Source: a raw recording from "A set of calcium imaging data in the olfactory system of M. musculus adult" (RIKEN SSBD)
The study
The authors image calcium with two-photon microscopy in olfactory sensory neurons and in mitral/tufted cell dendrites of living adult mice, under controlled nasal airflow and odor presentation. Across the collection, airflow rate, odor, dilution, and periodic versus continuous airflow are varied.

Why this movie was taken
It is one trial of a concentration series, a blank (no odor, inferred from the file name), as a comparison for the odor trials. The mouse is tracheotomized; artificial sniffing runs at one cycle per 0.6 s (inferred). GCaMP3 reports calcium in mitral/tufted cells of the olfactory bulb (dendrites in glomeruli, inferred). Both panels show the same 497 x 24 µm strip, 0.66 µm per pixel, enlarged 3x. Top: gray fluorescence. Bottom: dF/F against the mean of 48-53 s, 4 µm blur: black no change, red +30%, yellow +80%, white +150% or more, blue -25%, cyan -50%. 208 frames, 0.106 s apart, each the mean of 3 scans, cover 48.0 to 69.8 s of a 73 s recording. Stimulus times are not recorded; odor onset in the odor trials of this series is inferred at about 55 s. No motion or bleaching correction, so movement can mimic signal changes.

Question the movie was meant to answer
Without odor, does mitral/tufted cell fluorescence change during artificial sniffing, and if so where and when?

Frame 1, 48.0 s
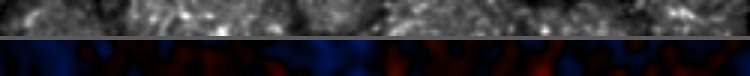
The strip cuts across several neighbouring glomeruli of the olfactory bulb, where mitral and tufted cells spread their apical dendrite tufts to meet sensory axons from the nose. GCaMP3 fills these dendrites, so they appear as rounded patches of textured neuropil, roughly 40-105 µm wide, with bright points that are probably thicker dendrites or small cell bodies. The darker gaps between them are probably borders with unlabelled periglomerular cells, glia or vessels.

In other work, each glomerulus collects axons from sensory neurons expressing one odorant receptor. Their glutamate depolarizes the tufts, and calcium enters through NMDA receptors and voltage-gated channels, while local interneurons restrain the output. Sensory neurons can also respond to airflow pressure, so sniffing clean air could drive some glomeruli rhythmically. This blank trial tests that possibility, with artificial sniffing standing in for breathing through the nose.

At present calcium in most dendrites sits near its 48-53 s average, which spans many sniffs and so need not be a resting level. The glomerulus at one end and a small one nearer the middle are about 3-5% below their own means, while parts of their neighbours are slightly above. These differences follow glomerular territories to some degree, which hints at separate ongoing activity, but one frame cannot distinguish this from noise, tissue movement or a phase of the sniff cycle.

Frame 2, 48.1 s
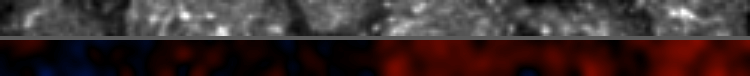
Calcium appears to rise together in the dendrites of the glomeruli in one half of the strip, while those in the other half stay near their means. Within one 0.1 s frame, GCaMP3 fluorescence averaged over each of these tufts goes from about its mean to roughly 7-11% above it, strongest in the end glomerulus. The increase starts abruptly at the border beside the small middle glomerulus, which only returns from slightly below its mean to about zero, and it weakens in some of the gaps between tufts.

This respect for glomerular borders fits synaptic input reaching some glomeruli and not others, perhaps from sensory neurons driven by the airflow of a sniff, with calcium entering as the tufts depolarize. Spontaneous network activity could look the same. Because the rise spans several neighbours at once, a small focus shift is also possible, although the bright dendritic points stay in place. A sniff-driven signal should fall and return about every 0.6 s in the same glomeruli; one rise cannot show that.

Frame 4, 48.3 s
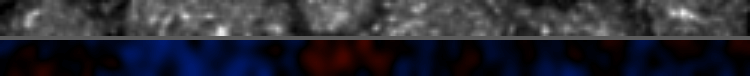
Calcium in the dendrites of the half-strip that rose last time falls back, while the small middle glomerulus peaks later, so the glomeruli are not moving in step. The earlier group still sits above its mean at 48.2 s, but weaker, and is 1-2% below it by 48.3 s. The middle tuft brightens at 48.2 s and stays up, about 5% above its mean, as its neighbours fall. The broad glomerulus on its other side drops steadily, to roughly 6% below its mean.

Staggered timing like this would fit sniff-driven input reaching glomeruli at different phases; in other work, mitral and tufted cells do lock to different phases of the sniff (PMC7378796). Local inhibition might help end the rise, but nothing here shows it.

The speed is not by itself evidence of movement. GCaMP3 fluorescence falls over roughly 0.2 s in other beating cells (PMC4630588), so a loss of about 12 percentage points in 0.2 s is within its reach if calcium was already high on average. The test is whether this order repeats near 48.7 s.

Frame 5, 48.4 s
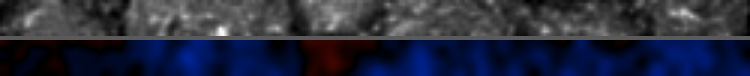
Calcium in most of the mitral/tufted dendrites is now at a low point, probably the quiet part of a cycle in which pumps and exchangers clear calcium faster than it enters. The glomeruli that rose together at 48.1 s continue down to roughly 6-8% below their mean, including the end glomerulus with the bright dendrites. The broad glomerulus on the other side of the small middle one stays low. Because the reference averages many cycles, values below it need not mean active inhibition.

The small middle tuft still holds calcium about 4% above its mean, though a weaker patch just beside it has gone. The glomerulus at the opposite end stays near its mean. One tuft staying up between two falling neighbours argues against a uniform dimming or focus change, and supports glomerulus-specific timing. Uneven tissue movement cannot be excluded from so few frames, but the bright points keep their places. No rhythm is shown yet; a renewed rise near 48.7 s would support one.

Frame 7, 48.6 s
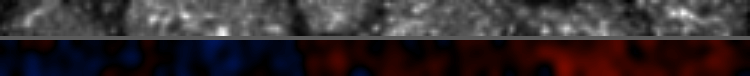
Calcium rises again in the mitral/tufted dendrites of the same half-strip as at 48.1 s, the first sign that this activity may recur. The end glomerulus and the one next to the middle tuft swing from about 7-8% below their means at 48.5 s to 3-5% above them at 48.6 s. The glomerulus next to the end one leads, already near its mean at 48.5 s, and now rises most, to about 8%; at 48.1 s the end glomerulus was strongest.

The small middle tuft has almost lost its signal by 48.5 s, then rises weakly with them. The broad glomerulus beyond it only starts recovering, and the opposite end stays slightly low.

The two rises start about 0.5 s apart, compatible at this frame rate with the 0.6 s sniff cycle, so airflow-driven sensory input is probable. Two rises cannot establish a rhythm, however, and the mouse's own tracheal breathing could move the tissue at a similar pace.

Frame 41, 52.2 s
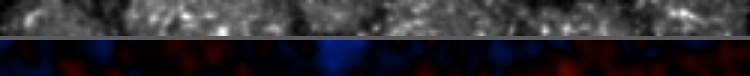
Calcium in the mitral/tufted dendrites now beats steadily with the sniff. In the half-strip that led earlier it peaks every 0.6 s, and the broad glomerulus beside the small middle one beats at the same pace from about 49.3 s. In the end glomerulus the peaks reach roughly 6-10% above the mean and the troughs 7-12% below it. A regular return in the same tufts is what airflow-driven sensory input predicts.

The strength of each beat varies by glomerulus. The broad glomerulus gives an unusually large rise at 51.7-51.8 s, about 11% above its mean, while the former leaders make a smaller one on the same beat and sink again by 52.0-52.1 s. The small middle tuft peaks about 12% up near 51.3 s, then misses the next rise and is about 6% below its mean at 52.2 s, when most other tufts are near their means.

So the earlier active and quiet halves were unequal in strength rather than separate in kind. The rhythm comes from something shared, probably the sniff, and each glomerulus scales it differently from cycle to cycle, perhaps through fluctuating sensory input, local inhibition or ongoing network activity. Independent scaling of neighbours argues against uniform dimming.

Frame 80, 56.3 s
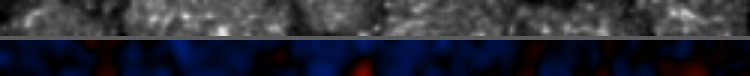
Calcium in the mitral/tufted dendrites of the end glomerulus steps up near 55.2-55.3 s, close to when odor would begin in the other trials, although this is a blank. Until then its beats peak at roughly 8-11% and sink to about 10% below its mean; afterwards they peak at 20-22% (55.4 and 55.9 s) and fall only to about the mean at 55.7 and 56.2 s. The bright dendrites and the neuropil around them scale up together without changing pattern, which fits a rise in calcium better than tissue sliding through the focal plane.

The 0.6 s beat continues on top of the step. The neighbour of the end glomerulus peaks at about 14-15% for two beats, the next one only reaches about 8% at 55.9 s, and the small middle tuft stays at or below its mean. The broad glomerulus makes single strong beats near 53.0 and 55.3 s, so strength still varies between tufts.

The step could reflect a flow change when a valve switches, traces of odor in the line, or a spontaneous increase in drive; nothing here identifies which. A small spot at the middle glomerulus's edge also brightens and stays up, probably a bright structure drifting into view.

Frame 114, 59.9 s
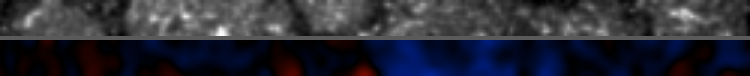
Calcium in the end glomerulus's dendrites stays elevated throughout these 3.5 s while still beating with each sniff. Its peaks remain near 16-22% and its troughs mostly lie within a few percent of its mean, so the step is a sustained response of this glomerulus. In the last cycle it climbs from about 3% below its mean at 59.3 s to about 22% above it at 59.5 s, then is slightly below again by 59.8 s.

The other tufts keep the same 0.6 s beat without such a step. The neighbour peaks at about 7-11%, and the broad glomerulus has one large beat of about 12% near 58.9 s. The small middle tuft, quiet before, begins beating more strongly from 58.9 s. At 59.6-59.7 s it and the opposite end glomerulus peak weakly and outlast the broad glomerulus between them, as the middle tuft did at 48.3 s; sensory input reaching glomeruli at different sniff phases would explain this.

The glomerulus between the middle tuft and the leading group slowly loses height, barely exceeding its mean at 59.5 s and ending about 8% below. Weaker drive or slow focus drift could cause this.

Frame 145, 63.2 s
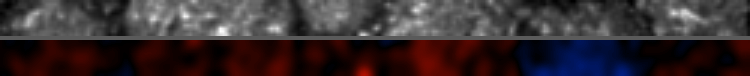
Calcium in the end glomerulus's dendrites loses its sustained elevation: peaks of roughly 18-21% near 60.1 and 60.7 s shrink to about 11% at 61.3 s and only 2% by 62.5 s. Its neighbour then sinks further and from about 61.5 s stays below its own mean, between roughly 4 and 13% under, even at its peaks. Both tufts keep beating about every 0.6 s on this lower level, as near 62.5 and 63.1 s, so the sniff drive continues while average calcium falls.

The drop stays within these two glomeruli. The broad glomerulus and the one across the small middle tuft still rise by roughly 6-8% on those two beats; the middle tuft peaks at about 13% near 60.8 s before going quiet, and the opposite end glomerulus holds its signal at 62.6 s as others fall.

The neighbour's dendrites dim together in an unchanged arrangement, so lower calcium is more likely than drift. Adaptation of sensory input or local inhibition could lower it. In other work, suppressed mitral/tufted calcium usually accompanies reduced glutamate input (PMC8059884), which makes weaker input a reasonable first guess. The still-brightening spot beside the middle tuft is a separate, local effect of slow tissue shift.

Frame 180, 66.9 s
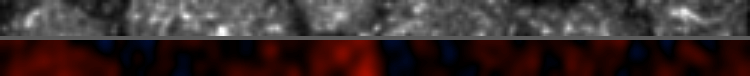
Calcium in the end glomerulus and its neighbour returns abruptly from its depressed level at 66.5-66.7 s, on the rising side of one sniff. Through most of this interval both beat every 0.6 s on a lowered level, the neighbour never rising clearly above its mean. In two to three frames the neighbour goes from about 10% below to 10-11% above, and the end glomerulus from 10% below to 13% above.

All tufts rise together on this beat. The trough at 66.4 s is 8-10% deep in the half-strip that led at the start and only 2-3% elsewhere; by 66.6-66.8 s the small middle tuft and the opposite end glomerulus rise too, to about 11% and 7%, and again outlast their neighbours, as near 59.6 s. This recurring lag probably reflects input arriving at a later sniff phase.

The sudden return, timed to a sniff and strongest in the two low glomeruli, is hard to explain by slow drift, and no matching sideways jump of the tissue is seen. Relief from suppression or a recovery of sensory drive is more likely. The spot at the middle tuft's edge stays well above its mean even in the trough, probably because tissue has shifted there since the reference period.

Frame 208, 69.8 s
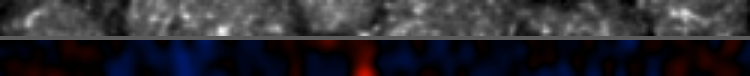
Mitral/tufted dendrites finish this blank trial still beating with the sniff. For about a second and a half after the recovery, average calcium is slightly raised in most tufts, and near 67.9 s the broad and end glomeruli both peak about 16% up and their neighbours at 13%; the beats then shrink toward their earlier size. At 69.1 s most tufts peak, the half-strip that led at 48.1 s sinks to roughly 5-9% below by 69.4-69.5 s, and the end glomerulus rebounds to about 13% by 69.7 s and is near its mean at 69.8 s. These peaks lie about 0.6 s apart, the sniff period. The opposite half falls less, and its end glomerulus falls later, as before.

The end glomerulus loses about half of its trough-to-peak swing in the final 0.1 s, which is fast for GCaMP3 but too brief a sample to show movement. The middle tuft stays near or slightly below its mean while its neighbours peak, so its late peak is not seen in this cycle. The spot at its edge stays roughly 20-30% up through every phase, which supports lasting tissue displacement there rather than dendritic activity.

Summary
Mitral and tufted cells spread dendrite tufts into glomeruli, where axons from nasal sensory neurons excite them. In other work, calcium enters as tufts depolarize, and sensory neurons also respond to airflow (PMC13116878). Here GCaMP3 fluorescence in all six glomeruli beats with a period of 0.60 s, the inferred sniff period, for the whole record. The beat differs by glomerulus: about 20% from trough to peak in the bright end glomerulus, 10-14% in its two neighbours and the broad glomerulus, and 5-7% in the small middle tuft and the opposite end glomerulus.

On top of the beat, the end glomerulus steps up near 55.2 s, peaks at roughly 16-22% until about 61 s, then sits mostly below its mean until 66.4 s. Its neighbour is depressed over the same late period, and both recover abruptly at 66.5-66.7 s. Sideways movement paced by the sniff is 0.1 µm or less, and the dendrites brighten and dim in a largely unchanged pattern, so calcium is the likely main source of both the beat and the slower changes. Slow drift of about 0.3-0.7 µm does affect a spot beside the middle tuft, and sniff-paced focus changes are not fully excluded.

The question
Yes, fluorescence changes without odor. It changes in every glomerulus of the strip, in each sniff cycle, with glomerulus-specific strength and timing. At 48.4 s most tufts are low while the middle one is high; at 52.2 s the middle one is low. The slower response is local: up in the end glomerulus from about 55.2 to 61 s, down in it and its neighbour at 63.2 s, and near the mean again by 69.8 s. Airflow-driven sensory input is the probable cause of the beat, but airflow was not recorded, so the link to a sniff phase and the exclusion of residual odor remain inferred.

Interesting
1. The end glomerulus steps up near the inferred odor onset, lasts about 6 s, then undershoots. A valve-related airflow change, residual odor or spontaneous drive could cause this; its confinement to one glomerulus and unchanged dendrite pattern make focus drift unlikely. I am confident of the pattern, not the cause. Repeat blanks with recorded valve times and flow, and with the valve disabled.

2. The small middle tuft (48.4 s) and the opposite end glomerulus peak on average about 55-65 ms after the end glomerulus, while the broad glomerulus peaks about 20 ms before it. The timing changes at glomerular borders, which fits input or cell types that prefer different sniff phases, as tufted and mitral cells do in other work (PMC7378796). Fairly high confidence in the average lag, though single cycles vary; moderate confidence in its neural origin. Record airflow, add a calcium-insensitive red marker, and block the nasal flow.

3. The glomerulus beside the bright end one is low from about 61.5 s, including at 63.2 s, but keeps a smaller sniff beat and jumps back at 66.5-66.7 s. Reduced sensory input or local inhibition could explain it; the uniform dimming and sudden return argue against drift. Moderate confidence that calcium falls, low confidence in the mechanism. Image glutamate and calcium together with motion correction, then block GABA receptors locally.

